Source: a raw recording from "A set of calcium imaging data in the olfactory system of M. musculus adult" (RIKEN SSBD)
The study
In vivo two-photon GCaMP imaging of the adult mouse olfactory system, from sensory neurons and their axon terminals in glomeruli to mitral/tufted cells. The recordings compare activity during nasal airflow and during odors at several dilutions.

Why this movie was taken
It is one full-field recording of an odor series. A living, tracheotomized adult mouse, with GCaMP3 inferred to be in mitral/tufted cell dendrites in glomeruli, is given enanthaldehyde (1:100, inferred from the file name) under artificial sniffing (one cycle per 0.6 s, inferred). Both panels show the same 509 x 509 µm field. Left: fluorescence in gray. Right: dF/F against the mean of 48-53 s; black no change, red +30%, yellow +80%, white +150% or more, blue -25%, cyan -50%. The 88 frames, 0.429 s apart, cover 39.9-77.3 s of an 81 s recording. Odor times were not recorded; onset near 55 s is an inference. Frames are 3-frame running means and spatially smoothed, without motion or bleaching correction. Sniffs cannot be resolved; flicker or banding may be aliasing.

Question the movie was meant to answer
Does fluorescence change around the inferred odor time, and if so where, in which direction and for how long?

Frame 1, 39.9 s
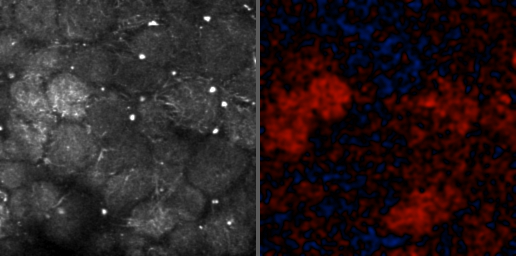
The field is the glomerular layer of a living mouse's olfactory bulb, where rounded glomeruli, many roughly 70-100 µm across, pack side by side. From other work, sensory neurons expressing the same odorant receptor converge their axons on a glomerulus and release glutamate onto the dendritic tufts of its mitral and tufted cells, while periglomerular and short-axon cells restrain or coordinate them. The GCaMP3 signal, inferred to lie in those tufts, reports calcium entering as the dendrites depolarize. The fine neuropil texture and thin processes between glomeruli fit dendrites, though single cells cannot be followed. Enanthaldehyde, a seven-carbon aldehyde, should engage only glomeruli whose receptors bind it, and inhibition could lower calcium in others.

The inferred odor onset is still about 15 s away, yet the bulb is not uniformly quiet. A cluster of neighbouring glomeruli, a separate group, and more weakly a third area hold calcium signals roughly 10-18% above their 48-53 s level, while most others sit near it. Because the excess follows glomerular territories, it probably reflects ongoing input, perhaps driven by airflow since sensory neurons can respond to mechanical stimulation, or spontaneous network activity. Aliased sniff rhythm or slow bleaching could contribute, and one frame cannot separate these.

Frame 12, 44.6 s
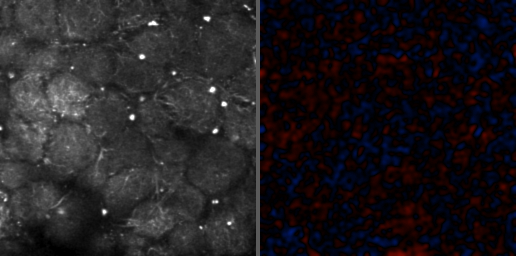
Individual glomeruli are active and falling silent on their own schedules, before the inferred odor. The neighbouring glomeruli that began elevated lose most of their excess calcium within about a second. Meanwhile the glomerulus with radiating dendrites keeps its calcium about 12% above reference across its whole rounded territory until 41.2 s, then empties to about 3% by 42.0 s. The first cluster rises again, more weakly, near 42.9 s, and by 44.6 s nearly all the field is close to its reference level.

Activity filling one glomerulus suggests its tufts depolarize together. In slices, sister mitral cells share such spontaneous depolarizations through gap junctions and glutamate spillover, with periglomerular inhibition probably limiting them; airflow-driven input could trigger them here. The drops are probably faster than shown, since GCaMP3 decay and frame averaging stretch them.

Slow bleaching cannot explain these separate rises and falls; sniff aliasing with different glomerular phases remains possible, though the bursts do not recur at constant strength.

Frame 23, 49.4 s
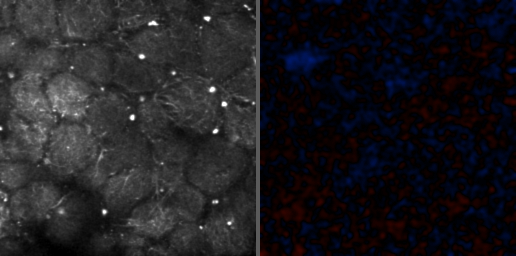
The mitral and tufted tufts remain in low-level spontaneous activity, and the larger bursts seen earlier do not return. The clearest event is in one small glomerulus bordering the bright pair. Its calcium builds weakly from about 45.5 s, peaks near 47.6 s at about 10% above reference, is back near reference by 48.5 s and falls about 8% below it by 49.4 s.

That swing, confined to one territory, fits shared excitation of its tufts that then lapses. The dip could reflect periglomerular inhibition or simply less excitatory input. It need not mean suppression below rest: the reference is the 48-53 s mean, so another burst in this glomerulus within that window would make its quiet state look negative.

Elsewhere, a broad weak rise across several glomeruli at 47.6 s is largely gone by 48.5 s, so slight tissue movement or sniff aliasing is as plausible as coordinated activity. The present calm is also partly built in, because the frame lies inside the reference window.

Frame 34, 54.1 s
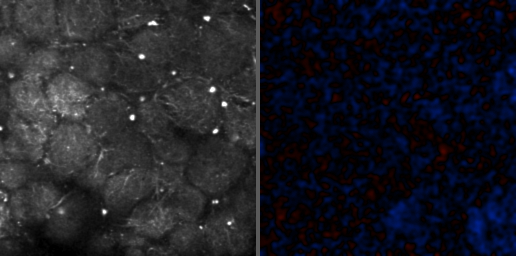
The mitral and tufted tufts keep fluctuating weakly, and no glomerulus yet shows an odor-like rise. A glomerulus above the centre of the field gains only about 5% near 51.9 s, stays raised at 52.4 s and is back near reference by 53.2 s. The small glomerulus bordering the bright pair rises slightly at 50.2 s and again at 53.2 s, so its earlier dip looks like a lull between weak bursts rather than lasting suppression.

The newest change is a drop of about 7-9% in two separate glomerular areas, one in the far corner and one with coarse dendritic strands. The stranded glomerulus was also low at 50.2 s and slightly raised at 52.4 s, so it is probably lapsing again as excitation wanes. The corner area falls at 53.2 s and stays low through 54.1 s, which could reflect less input or periglomerular inhibition. Slight tissue movement or sniff aliasing remains possible, and with the odor time unrecorded, neither drop can be tied to enanthaldehyde.

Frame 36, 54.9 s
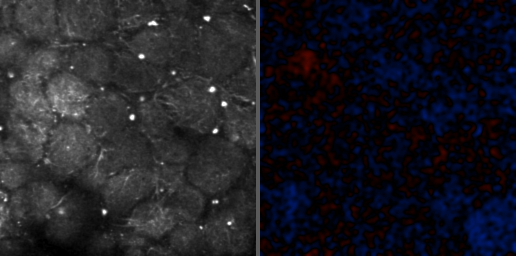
The small glomerulus bordering the bright pair, the one that has burst repeatedly, fires again. Its tufts go from near reference at 54.1 s to about 8% above it within one frame, and they hold that calcium at 54.9 s. By then a fainter rise reaches the edge of the neighbouring bright glomerulus, perhaps from shared input or lateral excitation, though it is close to the flicker. Because this burst resembles the earlier one at 47.6 s in size and place, it is probably spontaneous or airflow-driven rather than a first response to enanthaldehyde, despite falling close to the inferred onset.

The stranded glomerulus returns toward reference by 54.9 s, which fits a brief lapse in excitation. The corner area stays about 8% low across the interval, making passing flicker less likely there; reduced input, periglomerular inhibition or a slight focus shift could each sustain it. A new weak dip appears in a glomerulus on the opposite side, but in one frame only.

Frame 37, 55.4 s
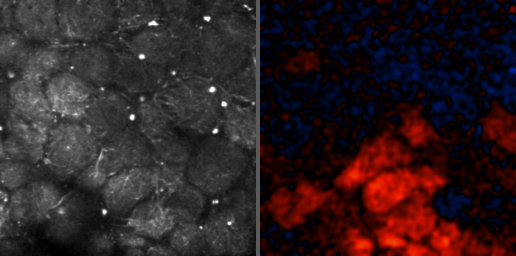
A large group of glomeruli has switched on together, the first event that looks like an odor response and close to the inferred onset. Within one frame, mitral and tufted tufts across much of one half of the field go from near reference to roughly 20-27% above it. The rise fills separate territories, and the structures stay in place, so movement or sniff aliasing is an unlikely cause. Enanthaldehyde probably drives sensory axons to release glutamate, letting calcium into the tufts through NMDA receptors and voltage-gated channels. Frame averaging probably dilutes this first rise and blurs its start by about a frame.

The opposite half is still near or slightly below reference, but this need not mean that its glomeruli are unresponsive: the field is scanned line by line, so an odor arriving in mid-scan would show first in the lines scanned later. Within the active half, one glomerulus beside strongly recruited neighbours stays about 3-5% low. It was already that low before, so it is simply not excited, and new lateral inhibition is unproven. The corner area recovers to about reference. The small bursting glomerulus still holds its weak rise, so where its spontaneous burst ends and any odor response begins cannot be told.

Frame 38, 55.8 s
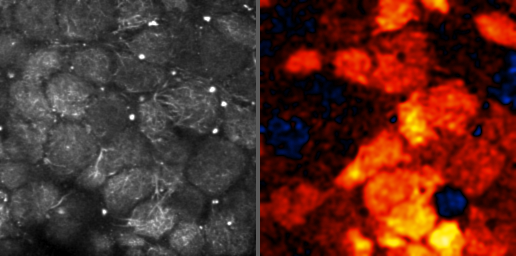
The odor-like response is now strengthening and recruiting more glomeruli. Tufts in the strongest early glomeruli climb to roughly 65-95% above reference, and many in the previously quiet half rise to 25-60%. Line-by-line scanning could itself make one half appear first. However, some glomeruli level with early responders rise only now, notably the large round one, and the one with radiating dendrites also follows, which suggests real differences in latency or slope. Receptor affinity, glutamate release and tufted versus mitral contributions probably set these.

The weakly low glomerulus beside the active group stays unexcited across its whole territory while its neighbours brighten, and is now about 7% below reference. The drop is barely larger than its pre-odor dip, so odor-linked suppression is possible but not yet established: periglomerular or short-axon cells may be inhibiting its tufts, or enanthaldehyde may be reducing ongoing activity in its sensory axons. Another glomerulus on the far side is also slightly low, and several others barely change, so the response is selective.

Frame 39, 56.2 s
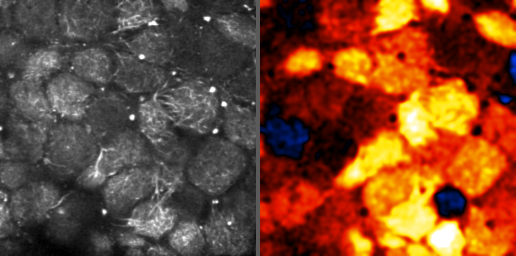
The excitatory response is still climbing. Tufts in the strongest glomeruli reach roughly 110-150% above reference or more, the glomerulus with radiating dendrites rises from about 35% to 80%, and the large round glomerulus more than doubles to about 57%. Sustained sensory glutamate release probably outpaces calcium clearance, although the three-frame mean would turn even an abrupt onset into a ramp like this.

Coarse strands leaving one strongly active tuft brighten with it, so calcium also rises in what are probably primary dendrites. In other work, action potentials back-propagate through these dendrites, which could explain it. Weak rises between glomeruli may come from passing dendrites or out-of-focus light.

The unexcited glomerulus beside the active group stays only about 8% low despite stronger neighbours, and the one on the far side about 5% low. Suppression is thus weak and has hardly deepened while excitation more than doubled in some neighbours, which does not look like inhibition scaling with nearby activity. Slow inhibition or reduced sensory input remain possible, and scattered light from active neighbours could mask some of the drop.

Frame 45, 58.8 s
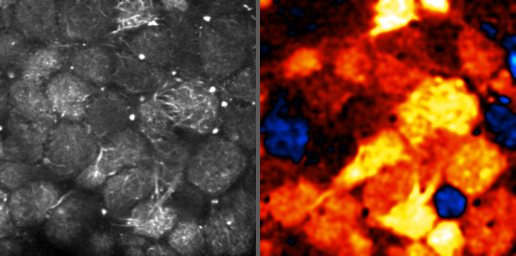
The odor response has passed its shared peak, and glomeruli now follow separate time courses. Tufts in most of the strongest early responders peak near 56.7 s, then diverge. The partner beside the glomerulus with radiating dendrites falls from about 140% to roughly 80%, whereas the radiating one peaks slightly later, near 115%, and still holds about 90%. A corner glomerulus drops from about 80% to near reference by 58.0 s, while its neighbour climbs slowly to 35% and stays there, as do tufts in the opposite lower half, near 40%.

Most strikingly, one edge glomerulus reverses from about 35% above reference at 57.1 s to roughly 5-10% below by 58.8 s, and its calcium is still falling. Because its neighbours stay raised, delayed periglomerular or short-axon inhibition could be overtaking its excitation, though a loss of sensory drive below its ongoing level would look the same. Receptor adaptation and presynaptic inhibition could shape the faster decays.

The small glomerulus beside the active group sinks from about 8% to 15% below reference, and the far-side one to about 10%, so suppression builds over seconds, more slowly than excitation. The deepest drop, about 40%, is in a sliver of a glomerulus cut by the field edge.

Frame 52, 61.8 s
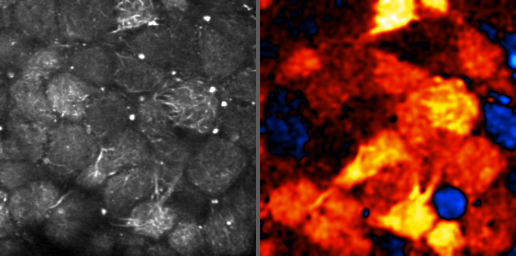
Odor-linked excitation is waning unevenly. Tufts in the partner of the radiating glomerulus fall from roughly 80% to 40% above reference, and those in the large round one from about 60% to 35%. The radiating glomerulus itself still holds about 65%, and the strongest upper-edge glomerulus remains above 100%. In the quieter half, one glomerulus falls from about 40% to 15% while its neighbour stays near 35%.

These declines take seconds, longer than GCaMP3 decay alone should need, so sensory input probably continues but weakens. Receptor adaptation, presynaptic inhibition of axon terminals or falling odor concentration could each contribute, to different degrees in each glomerulus. In other mice, glutamate release onto these tufts already varies this way between glomeruli, from brief to sustained, for a single odor [PMC8059884].

Suppression also diverges. A low glomerulus in the quieter half partly recovers, from about 10% to 5% below reference, mostly by 59.7 s. The small one beside the active group instead deepens, from about 15% to 20% low, although its neighbours dim, so its suppression does not simply scale with their activity. Sustained inhibition or persistently reduced sensory input would both fit.

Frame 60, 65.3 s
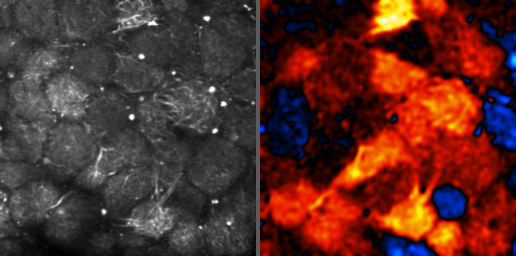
Mitral and tufted tufts are losing odor-linked excitation at different rates, and one glomerulus drops abruptly. The large round glomerulus holds near 31-35% above reference until 64.0 s, then falls to about 20% across its whole territory by 64.8 s. The radiating glomerulus eases more gradually, from roughly 65% to 47%. A sudden shared drop probably means these tufts lost sensory drive or received periglomerular inhibition, with GCaMP3 decay and averaging softening the step. Odor offset alone does not readily explain it, because a wedge-shaped glomerulus above the radiating one rises modestly, from about 33% to 41%. Release from inhibition, or renewed input there, could explain that rise.

Suppression also gains ground: a glomerulus at the field edge, beside the active one with coarse strands, goes from weakly low to roughly 20% below reference, mostly by 63.1 s. The small suppressed glomerulus eases slightly, from about 20% to 16% low, while its active neighbours fade. That again suggests sustained inhibition or lost input, rather than a direct readout of neighbouring activity.

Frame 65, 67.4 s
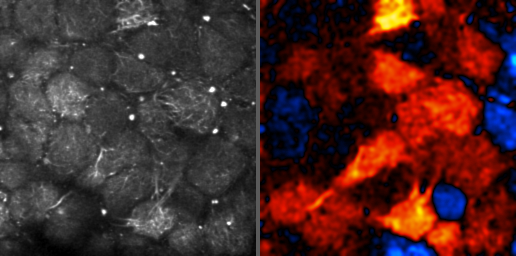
The tufts' odor-linked excitation keeps draining away, still at a different pace in each glomerulus. The radiating glomerulus slips from roughly 47% to 33% above reference, and the wedge-shaped one gives back most of its recent rise by about 66.1 s, so any release from inhibition or renewed input there was brief. Two touching glomeruli near the lower edge hold near 30-35% until 66.6 s; then one drops to about 17% by 67.4 s while its partner dims less, again pointing to separate sensory input or local inhibition.

A coarse strand crossing that pair stays brighter than the fading neuropil around it. It points toward the elongated active glomerulus and may be a primary dendrite of that glomerulus's cells, following their calcium rather than the local tuft's; slower calcium clearance in a thick process would also fit.

The small suppressed glomerulus stays about 16% low, and the low ones at the field edges do not recover as excitation fades, so lasting inhibition or reduced sensory input remains likely. A weakly responding glomerulus elsewhere has kept its reference brightness throughout, which argues against bleaching as the source of these deficits.

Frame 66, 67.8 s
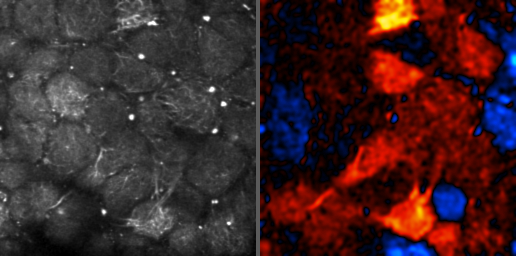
The tufts of the radiating glomerulus abruptly lose about half their remaining calcium signal, ending their gradual decline. They fall across the whole territory from roughly 33% to 15% above reference within one frame, and the elongated glomerulus drops too, from about 42% to 27%. A weakly active glomerulus in the quieter half also fades toward reference. The coarse-stranded and upper-edge glomeruli hold most of their signal, so this is not uniform dimming. Slight tissue movement shows at bright spots, but is unlikely to empty whole territories.

The falling tufts probably lost their sensory drive because the odor pulse ended. The same territories collapse within about half a second of this time in two other recordings of this odor, each about 12 s after the odor response began, which a spontaneous lapse in firing would not do; valve times are unrecorded, so this stays an inference. Tufts that hold their signal may have input that outlasts the odor.

Within the elongated glomerulus, a coarse strand now stands out from the dimmed neuropil, which fits slower calcium clearance in a thick dendrite. The small suppressed glomerulus stays low, so its deficit outlasts much of the nearby excitation.

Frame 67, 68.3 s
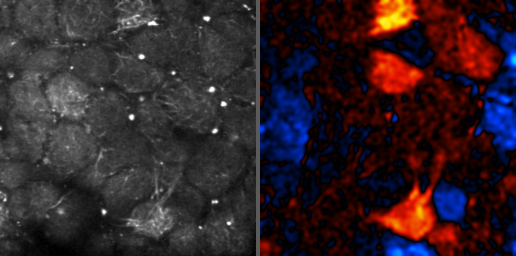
The tufts of the elongated glomerulus have nearly stopped responding, falling from about 27% above reference to about 4% in one frame. The weakly active glomeruli beside it, in the quieter half, return to about reference with them, and the radiating glomerulus also fades further. So steep and widely shared a fall, in territories that had been declining at different rates, fits the end of the odor pulse removing sensory drive from all of them at once. Other recordings of this odor show the same collapse at nearly the same time, which makes shared spontaneous inhibition or aliased sniff rhythm poor explanations. Frame averaging stretches the fall, so the real loss is probably faster.

The coarse strands inside these territories drop almost as fast as the neuropil, which weakens the earlier idea of slow calcium clearance in thick dendrites.

The upper-edge, wedge-shaped and coarse-stranded glomeruli keep most of their signal, so their input or firing outlasts the probable odor. The small suppressed glomerulus stays about 16% low, and the low area in the quieter half deepens and spreads. The small glomerulus that burst before the odor has lost its excitation and slips about 7% below reference.

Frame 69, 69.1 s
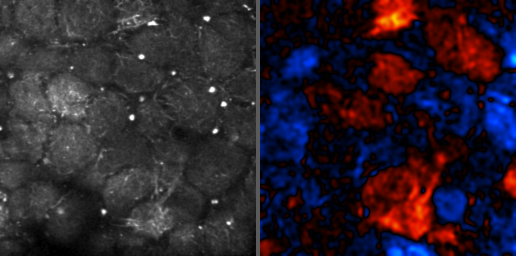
While odor-linked excitation drains from the strongest tufts, other glomeruli begin to fire, so activity is being redistributed rather than simply ending. The rounded glomerulus bordering the coarse-stranded one sits near reference until 68.7 s, then begins to fill across its whole territory, reaching about 10% by 69.1 s. A glomerulus on the inner side of the bright pair rises weakly, to just under 10%, and another at the field edge brightens to over 20%. The rounded and edge glomeruli make the same late rise in two other recordings of this odor, so a response to odor offset, through rebound, release from inhibition or sensory input that starts as the odor leaves, is more likely than a chance spontaneous burst.

Over the same interval the wedge-shaped glomerulus falls from about 30% to 15%, the upper-edge and coarse-stranded ones dim, and the radiating one slips slightly below reference. The small glomerulus that burst before the odor and then responded strongly plunges to about 19% below reference, so its excitation gives way to a deep trough, through inhibition or a pause in its ongoing input. Because rises and falls coexist, a field-wide focus change or bleaching is unlikely. The small suppressed glomerulus remains low, at about 13%.

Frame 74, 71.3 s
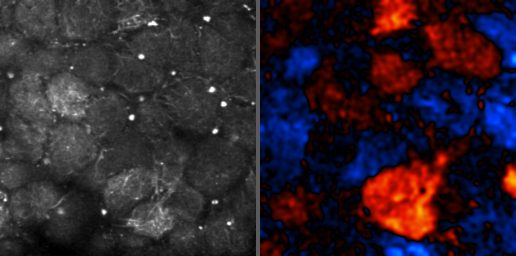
The tufts of the small, long-suppressed glomerulus have recovered. They ease from about 13% below reference at 69.1 s to 10% at 69.6 s, are near reference across the whole territory by 70.0-70.4 s, and end slightly above it. Inhibition of these tufts probably lifted, or their ongoing sensory input resumed, and since the same recovery follows the shared collapse by about two seconds in two other recordings, it is probably tied to the end of the odor. The adjoining active glomeruli brighten over the same interval, which argues against their activity being what suppressed it. Scattered light could add slightly but does not explain so complete a recovery. The reversal also makes bleaching an unlikely cause of this deficit.

The rounded glomerulus bordering the coarse-stranded one climbs from about 10% to 20% by 69.6 s and 30% by 70.9 s, then holds, while the coarse-stranded one regains some signal. This sustained, late activation fits renewed or rebound excitation better than a brief burst. Meanwhile the elongated glomerulus directly beside them falls to about 10% below reference, and a glomerulus in the quieter half rises weakly from 70.4 s. Other suppressed glomeruli stay low, so recovery is local rather than field-wide.

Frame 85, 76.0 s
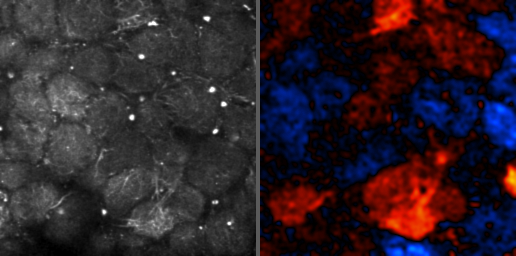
The bulb has not simply returned to its pre-odor state: late excitation is fading in some glomeruli while others gain or hold activity. Tufts in the rounded glomerulus bordering the coarse-stranded one stay near 25-30% above reference until about 73.0 s, then ease to roughly 17%, so their late activation was sustained but is waning. On the coarse-stranded one's other side, the small recovered glomerulus rises to about 12-13% by 72.1 s and stays there. That modest overshoot fits rebound excitation or renewed sensory input better than mere loss of inhibition.

Farther away, another glomerulus climbs from about 12% to 15-20%, and from 73.0 s a thick process leaving it brightens too, probably a dendrite sharing its depolarization.

The bright glomerulus drops from weakly raised to about 5% low, mostly after 75.2 s, while the glomerulus on its inner side stays weakly raised, again suggesting separate drive. The small pre-odor burster climbs from about 17% to 7% below reference, so its post-odor trough is lifting. Low areas at the field edges mostly persist, where lasting inhibition or reduced input is more likely than bleaching, because a weakly responding glomerulus keeps its reference brightness.

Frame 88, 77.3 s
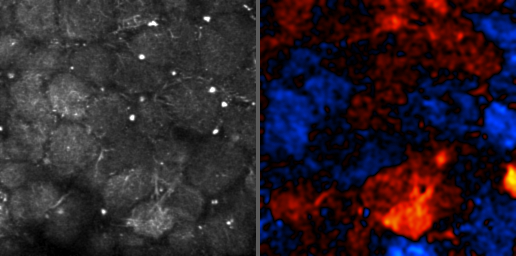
The tufts are still trading activity as the recording ends. The coarse-stranded glomerulus dips from roughly 37% to 30% above reference and returns to 40% in the last frame, while its late-activated rounded neighbour eases to about 14%. The small recovered glomerulus on its other side slips from about 15% to 8% but is still above reference, so its overshoot has weakened rather than ended. Opposite changes in touching territories suggest separate sensory drive or local inhibition; slight tissue movement shows at one bright spot but would not produce this pattern.

The upper-edge glomerulus fades to about 16-20% by 76.9-77.3 s. The distant glomerulus with the thick process holds near 20% until 76.9 s, then eases to about 15%, and its process dims alongside it, as expected if they share one depolarization. The bright glomerulus and its low neighbours deepen to about 10-13% below reference.

Over the whole movie, excitation near the inferred odor time was selective and lasted from about 2 s to over 20 s. Many territories emptied together near 68 s, probably as the odor ended, and others then became active or sank below reference. Suppression was local, and several glomeruli had not returned to reference.

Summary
In each glomerulus, sensory axons release glutamate onto mitral and tufted tufts, while local interneurons can inhibit both axons and tufts. GCaMP3, inferred to be in the tufts, reports the resulting calcium.

Before the inferred odor, individual glomeruli fluctuated independently, by no more than about 15-18% above reference (39.9-54.9 s). At 55.4 s many rose together, and most of the strongest peaked near 56.7 s, some near or above 150%. Responses then diverged: one edge glomerulus reversed to below reference by 58.8 s, while others stayed active for over 10 s. The radiating and elongated glomeruli, with many others, lost their remaining signal together at 67.4-68.7 s, probably as the odor ended, but the upper-edge and coarse-stranded ones kept theirs.

A small glomerulus sank gradually, from about 7% low at 55.8 s to 20% low near 61 s, and recovered between 68.7 and 70.4 s. A rounded neighbour of the coarse-stranded glomerulus activated late, from 69.1 s, while the glomerulus that had burst before the odor fell about 20% below reference. At 77.3 s the bulb was still a mosaic of raised and lowered glomeruli, consistent with separate sensory drive and local inhibition.

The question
Fluorescence clearly changes near the inferred odor time. It rises in many, but not all, glomeruli from 55.4 s, is strong by 56.2 s and remains patterned at 61.8 s. Some increases fade within about 3 s, many end together near 68 s, and a few last more than 20 s. Local decreases appear in the small glomerulus (55.8-69.6 s) and at the field edges, reaching about 40% in one sliver, some persisting at 77.3 s. A second set of rises and falls follows from about 69 s.

The movie answers where, in which direction and for how long. Two other recordings of the same odor and field repeat the onset, the collapse about 12 s later and the late changes, each to within about half a second, whereas this movie's pre-odor bursts are not repeated at the same times. That makes an odor-locked response very likely, with a pulse of about 12 s. Valve times and a no-odor blank are still missing, so an airflow change delivered with the odor is not excluded. A weakly responding glomerulus stays within about 4% of reference throughout, so bleaching does not explain the late deficits.

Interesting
1. The small glomerulus stayed low beside active neighbours and recovered about two seconds after the probable odor end. Local suppression is fairly certain, because it recurs, more weakly, in the two other recordings; whether inhibition or lost sensory input caused it is not. In other mice, suppressed mitral/tufted calcium nearly always came with suppressed glutamate input [PMC8059884], which favours lost input. Imaging glutamate or sensory axons alongside its tufts, then silencing periglomerular or short-axon cells, would separate these.

2. Some glomeruli activated late. The rounded one rose from 69.1 s, and a territory cut by the field edge, near or below reference at 61.8 s, rose from 68.3 s and is strongly raised at 77.3 s. Both repeat in the other recordings, so odor-offset activation is likely, with good confidence for the rounded one and moderate for the small edge one; rebound, disinhibition and late sensory input remain open. Varied pulse lengths, recorded valve times and blank trials would test it.

3. The end of the probable pulse emptied some glomeruli within about a second, drove the small pre-odor burster well below reference, and left the upper-edge and coarse-stranded ones raised for nearly 10 s more. Lingering odor or slow receptor recovery in some sensory neurons, or persistent local excitation, could explain the difference; confidence in the pattern is high and in the cause low. Measuring odor concentration in the nose while imaging glutamate on the tufts would test this.

